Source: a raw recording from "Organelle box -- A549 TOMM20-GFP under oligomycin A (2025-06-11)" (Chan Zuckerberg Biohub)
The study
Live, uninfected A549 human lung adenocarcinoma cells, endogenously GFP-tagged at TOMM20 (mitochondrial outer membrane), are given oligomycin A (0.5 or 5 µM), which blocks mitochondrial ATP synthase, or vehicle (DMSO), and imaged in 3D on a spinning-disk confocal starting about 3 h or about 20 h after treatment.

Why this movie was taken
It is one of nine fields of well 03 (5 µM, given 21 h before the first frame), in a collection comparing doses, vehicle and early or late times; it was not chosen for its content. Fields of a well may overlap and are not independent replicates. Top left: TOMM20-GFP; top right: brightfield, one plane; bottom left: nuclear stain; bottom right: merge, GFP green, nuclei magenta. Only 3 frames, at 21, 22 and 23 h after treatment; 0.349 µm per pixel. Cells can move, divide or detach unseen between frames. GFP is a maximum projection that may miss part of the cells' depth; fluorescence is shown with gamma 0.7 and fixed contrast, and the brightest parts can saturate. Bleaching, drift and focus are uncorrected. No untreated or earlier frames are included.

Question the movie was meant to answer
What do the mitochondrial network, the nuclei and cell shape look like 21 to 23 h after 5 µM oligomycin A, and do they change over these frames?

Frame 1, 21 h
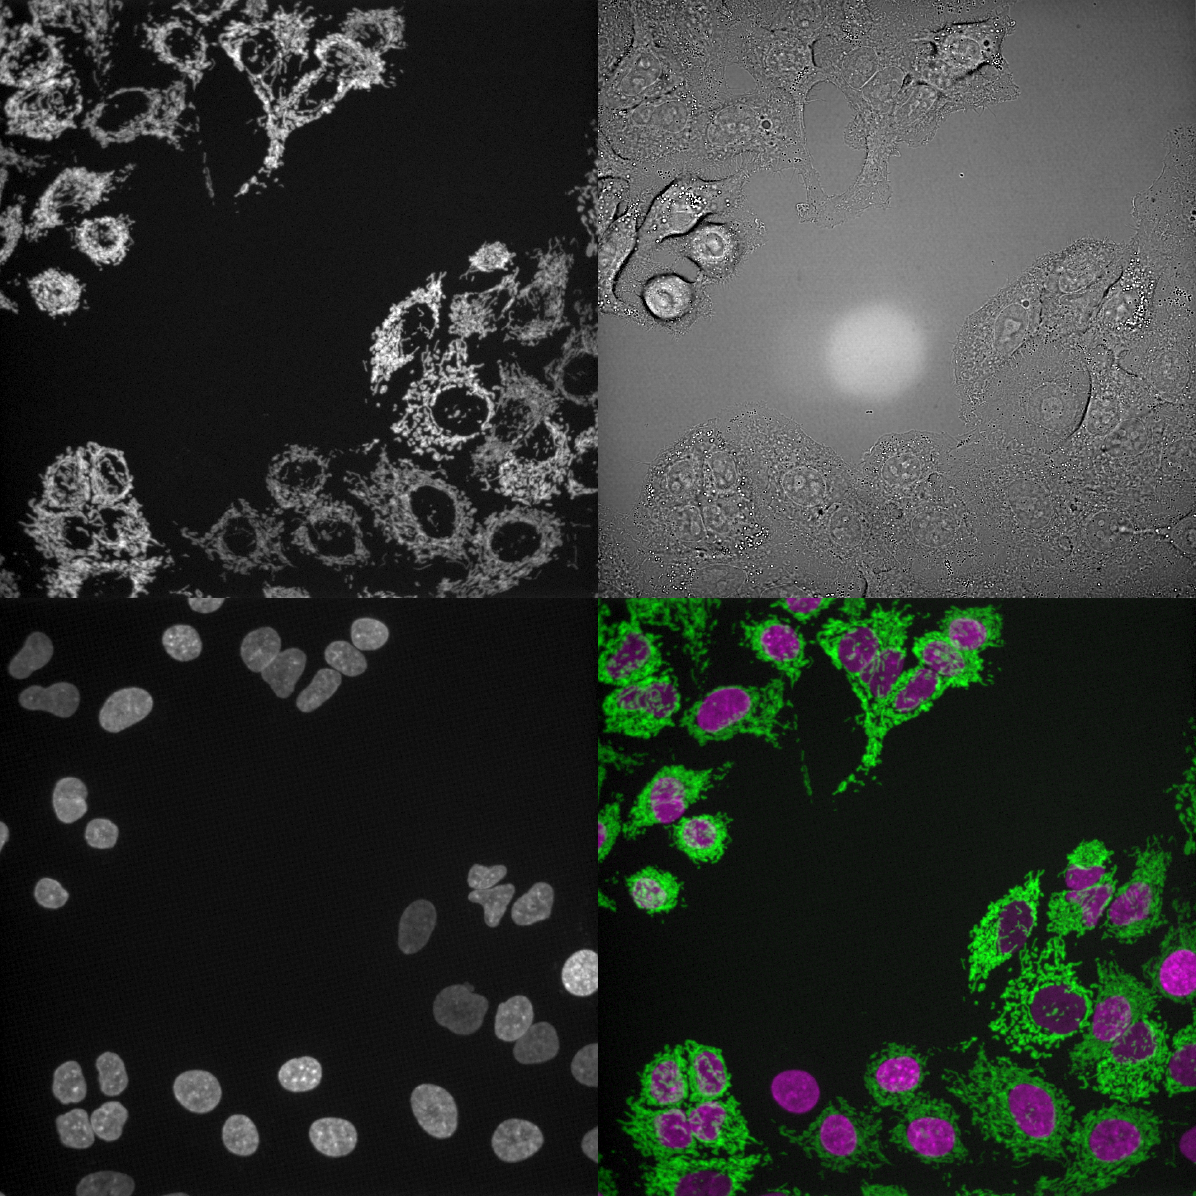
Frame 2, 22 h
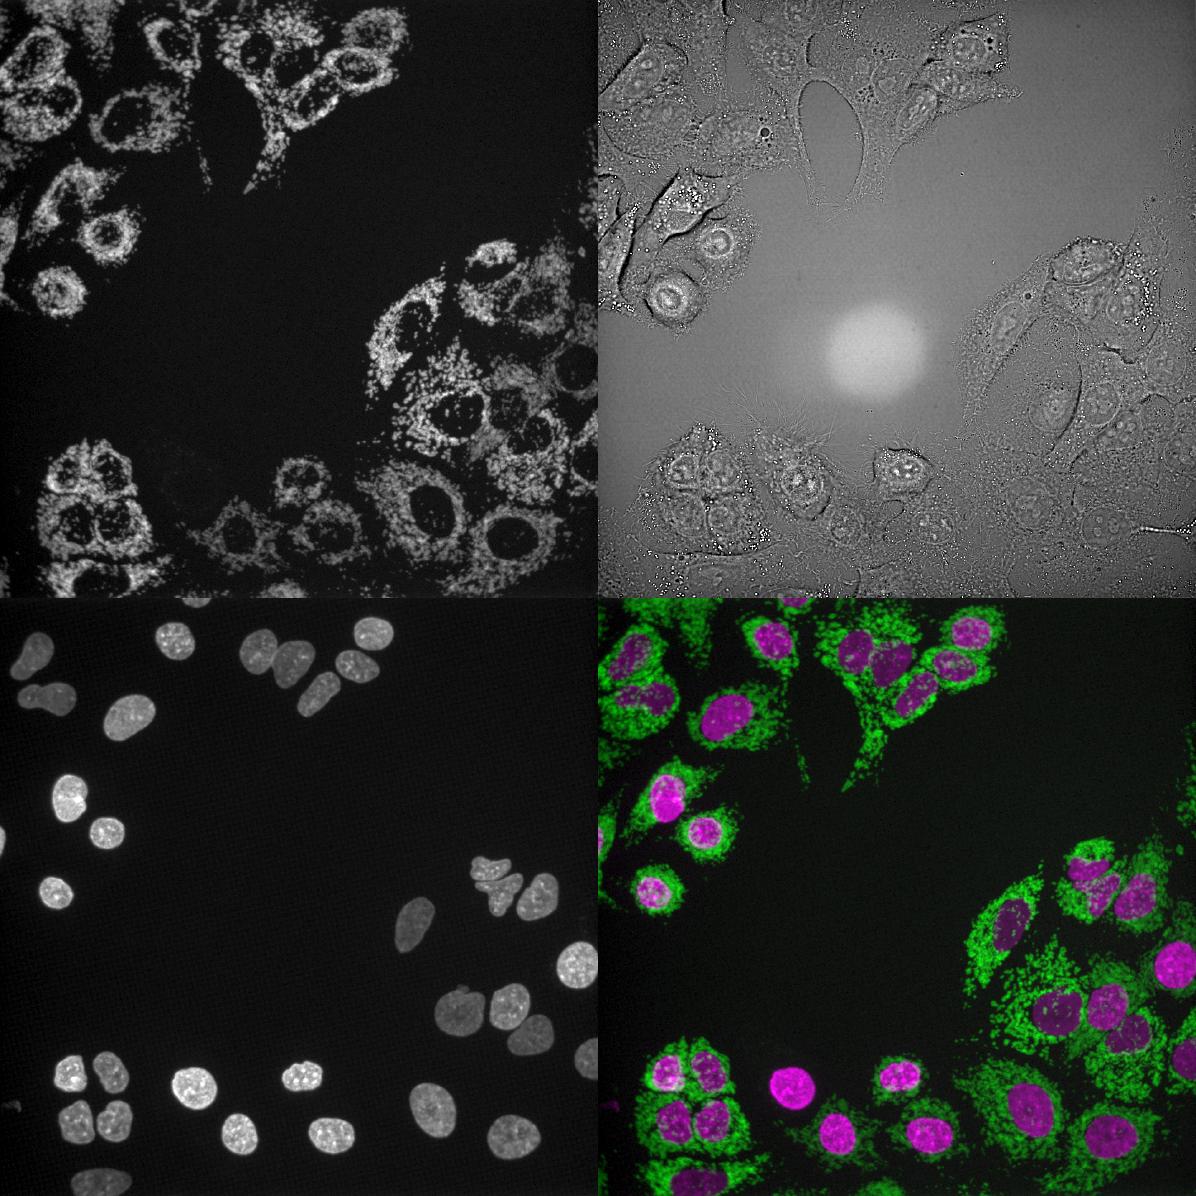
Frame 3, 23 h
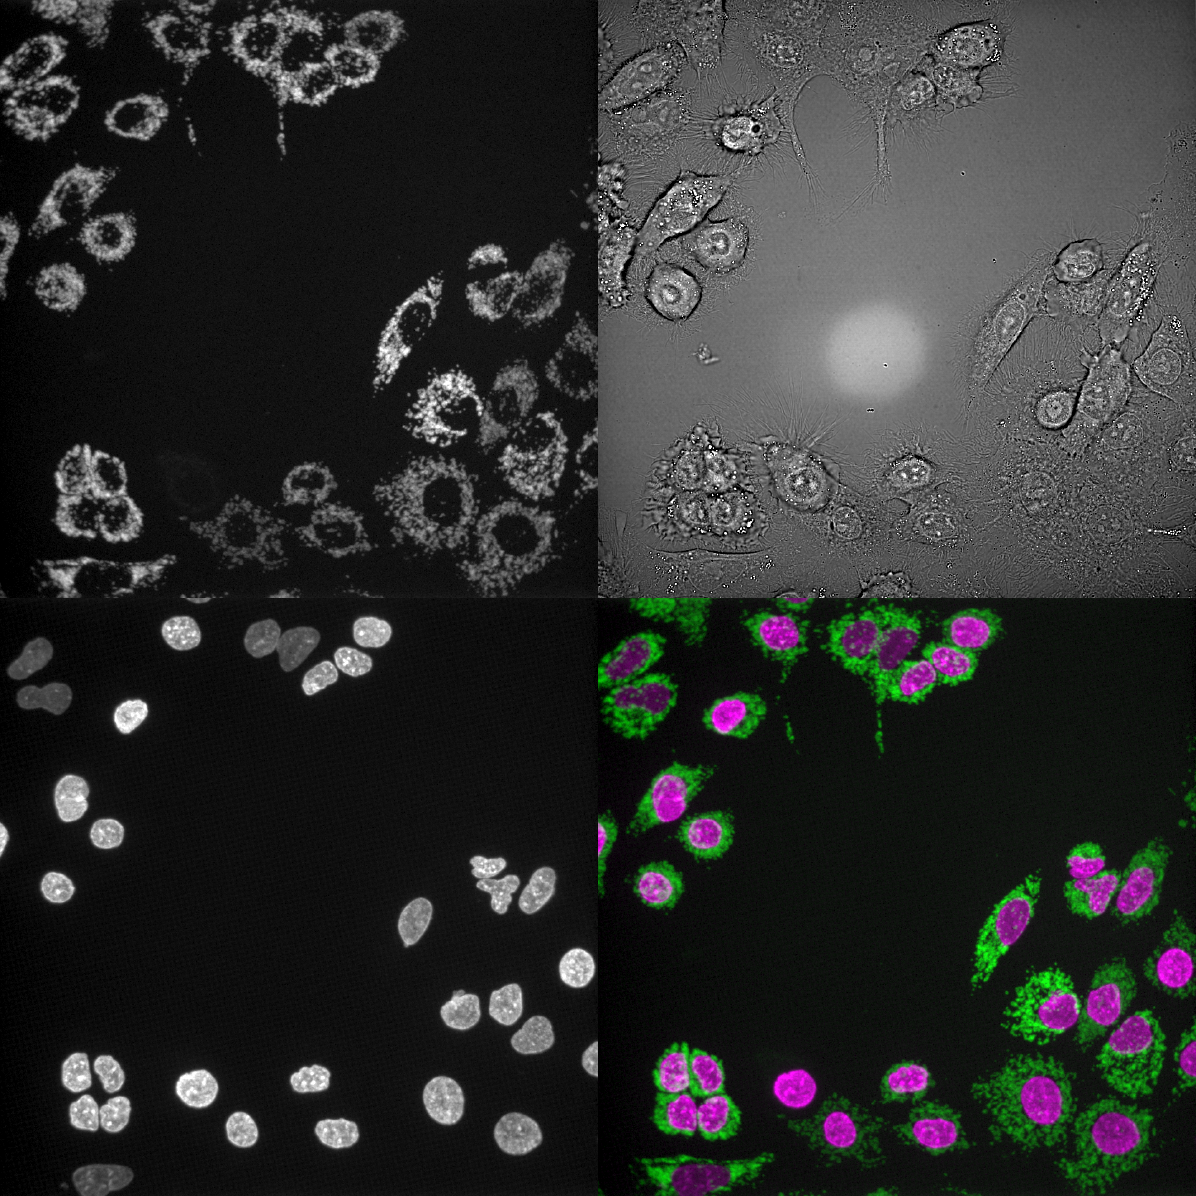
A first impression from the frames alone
Nuclei that resist the rise in stain sit in adjacent pairs. By 23 h most nuclei have brightened, but the four that stay dim form two pairs of touching cells, while other cells in the same groups brighten. Dim nuclei in the right-hand group (flat cell, elongated cell) do gain stain, so low starting brightness alone does not explain it. Inference: neighbours may be sisters or clonal relatives sharing a heritable state, such as stronger dye export, lower permeability or resistance to the stress. They may instead share a local condition such as contact or stain access. Both pairs also stay fairly broad, so resistance to dye entry and to contraction may go together. Two pairs could arise by chance.

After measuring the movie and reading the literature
Close neighbouring nuclei often gain stain alike
In four fields of one oligomycin-treated well, 45 of 54 pairs of lung cancer nuclei lying within about 4 micrometres of each other either both brightened or both stayed dim, against about 35 expected by chance; whether this is because they are sisters, touch, or share one cell was not tested.

Tests that would establish why neighbours agree could not be run: there are no lineages, no replicate wells, and binucleate cells were not removed by hand. The available kinship proxy came out against kinship, and an excess of dim pairs did not repeat in any of five other movies. Only the pattern is claimed.

In this field the four named nuclei rise 1.04- to 1.20-fold in two hours, against a median of 1.88. They form the two pairs described. Nuclei equally dim at the start rise about 3.5-fold, so starting stain is not the reason. A fifth dim nucleus at the bottom edge was missed. The dim nuclei shrink as much as the others (0.82 against 0.80), although brightfield suggests that their cells contract less. Only the upper-left pair is plainly two cells; the central pair shows no clear border.

Two dim pairs against 0.4 expected (p=0.044, cutoffs set afterwards) is weak evidence. Shuffling positions in all four 5 uM fields is stronger: 45 of 54 close pairs agree, against about 35 expected (summed). After cleaning, gain correlates at 0.62 (p=0.0003) below 4 um, falls to 0.23 at 4-9 um, and is absent beyond about 17 um. It remains without this movie, after removing starting stain, area and GFP, and when shuffling within tiles. In this movie itself nothing is seen beyond the closest gap. All four fields are one well.

Oligomycin resistance is not needed: 12 of 27 DMSO nuclei and 11 of 34 at 0.5 uM also gain little. Neighbour agreement there has the same sign but is not significant, with five or six pairs each, and in DMSO similarity extends across the field. No claim is made for those conditions.

Kinship, contact and shared cytoplasm remain open. Tracked sisters share fate more than equally close strangers (PMC6299096), and A549 sisters tend to die alike (PMC6039982). Here, though, resemblance in size or GFP does not predict similar gain, while a smaller gap does. A549 clones regenerate both dye-export states (PMC5113006), which argues against a fixed inherited one.

Projection or shrinkage may contribute to the gain, and shared nuclear depth was not tested; neither obviously makes only neighbours agree. What is left as new is small: similar stain gain in very close nuclei of one well, cause unknown. No paper accompanies the record and the dye is unnamed.

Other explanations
1. Chance. For: 2 pairs, p about 0.04, post hoc; dim-dim excess repeats in 0 of 5. Against: general agreement significant in 3 of 3 fields not used for the claim, though pairs share nuclei and all are one well. General pattern by chance about 4%; the dim-pair excess in this movie by chance about 50%.
2. Binucleate cells or split nuclei. For: strongest at 0-4 px; central pair lacks a clear border; other4's one dim pair (36, 37) has a nucleus split in segmentation. Against: upper-left pair is two cells; 0.23 remains at 4-9 um pooled, but not in this movie (-0.26). About 25%.
3. Contact or local environment. For: gap predicts agreement, resemblance does not; density correlates with gain in DMSO (0.49, p=0.01). Against: density does not in the other 5 fields; 9 of 54 near pairs are mixed. About 30%.
4. Lighting, focus or field-wide gradient. For: in DMSO similarity extends far (0.60 at 25-50 px, 0.32 at 80-130 px), so it is not shown to be local there. Against, for 5 uM: none by 50-80 px, tile shuffle p=0.0003. Nuclear height was not measured. About 5%.
5. Starting stain or cell cycle. For: in other3 gain strongly follows starting stain (-0.83). Against: pooled residual 0.54. Cell cycle is untested because stain is still rising.
6. Oligomycin resistance. Against: 12 of 27 DMSO and 11 of 34 0.5 uM nuclei also gain less than 1.3-fold. Stain accumulation or imaging stress may suffice; neither was tested.

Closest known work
NEAREST: PMC6299096 (passages opened). Colon cancer cells under cisplatin: sisters share fate more than unrelated cells at similar distances. Same: close relatives respond alike to stress. Differs: tracked lineages, death or survival, other cells and drug.
PMC6039982 (passages opened): A549 sisters under yessotoxin tend to die by the same modality. Same: cell line. Differs: lineages known, death mode.
PMC6303304 (passages opened): leukaemia cells, vincristine, sister time-to-death r=0.54. Differs: tracked sisters in trenches.
PMC5113006 (passages opened): A549 Hoechst heterogeneity and ABCG2 kinetics; clones from high or low cells contained both states after 30 days. Same: unequal stain in A549. Differs: flow cytometry, no neighbours.
PMC11468280 (passages opened): Hoechst live imaging, phototoxicity not excluded with higher-power objectives; bears on the imaging-stress rival only.
LEFT AS NEW: only that stain gain over two hours is similar between very close A549 nuclei in one well, with kinship untested. Searches showed no report of that, in the openly licensed part of the literature.

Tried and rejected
AGAINST THE READING: dim-dim excess in 0 of 5 other movies; mixed pairs fewer than expected in 6 of 6 but individually at p<0.05 in 3 (this movie, other2, DMSO); other3 rests on 5 pairs; resemblance does not predict agreement; this movie shows nothing at 4-25 px; DMSO similarity is not confined to neighbours.
NUCLEAR SIZE: no difference here; dim nuclei kept size better in DMSO (0.98 against 0.88, p=0.03) and perhaps other4 (1.00 against 0.85, p=0.054), not in other2, other3 or 0.5 uM. Gain against area ratio: -0.30, 0.06, -0.42, -0.48, -0.24, -0.35; significant in other3 and other4. Brightfield texture rises with gain in 5 of 6, not other3, where dim nuclei had the larger rise (1.80 against 1.36).
METHOD: unranked correlation reached 1.03 at 0-4 px (outliers, bad links), so ranks and cleaning were used. A 0.96 field-overlap score was background: pixelwise stain correlation is at most 0.64 and GFP at most 0.19. A sharp two-class split was not seen; the gain histogram is broad with a dip near 1.3-1.4.
RAW-DATA LIMITS: GFP is a maximum projection; how the stain image was made is not stated. Shrinkage concentrates stain and could supply part of the gain, but area-times-intensity also rises in most bright nuclei of this movie. Saturation compresses high gains; hourly sampling hides divisions. None obviously creates agreement limited to neighbours, but depth and height shared by neighbours were not tested.

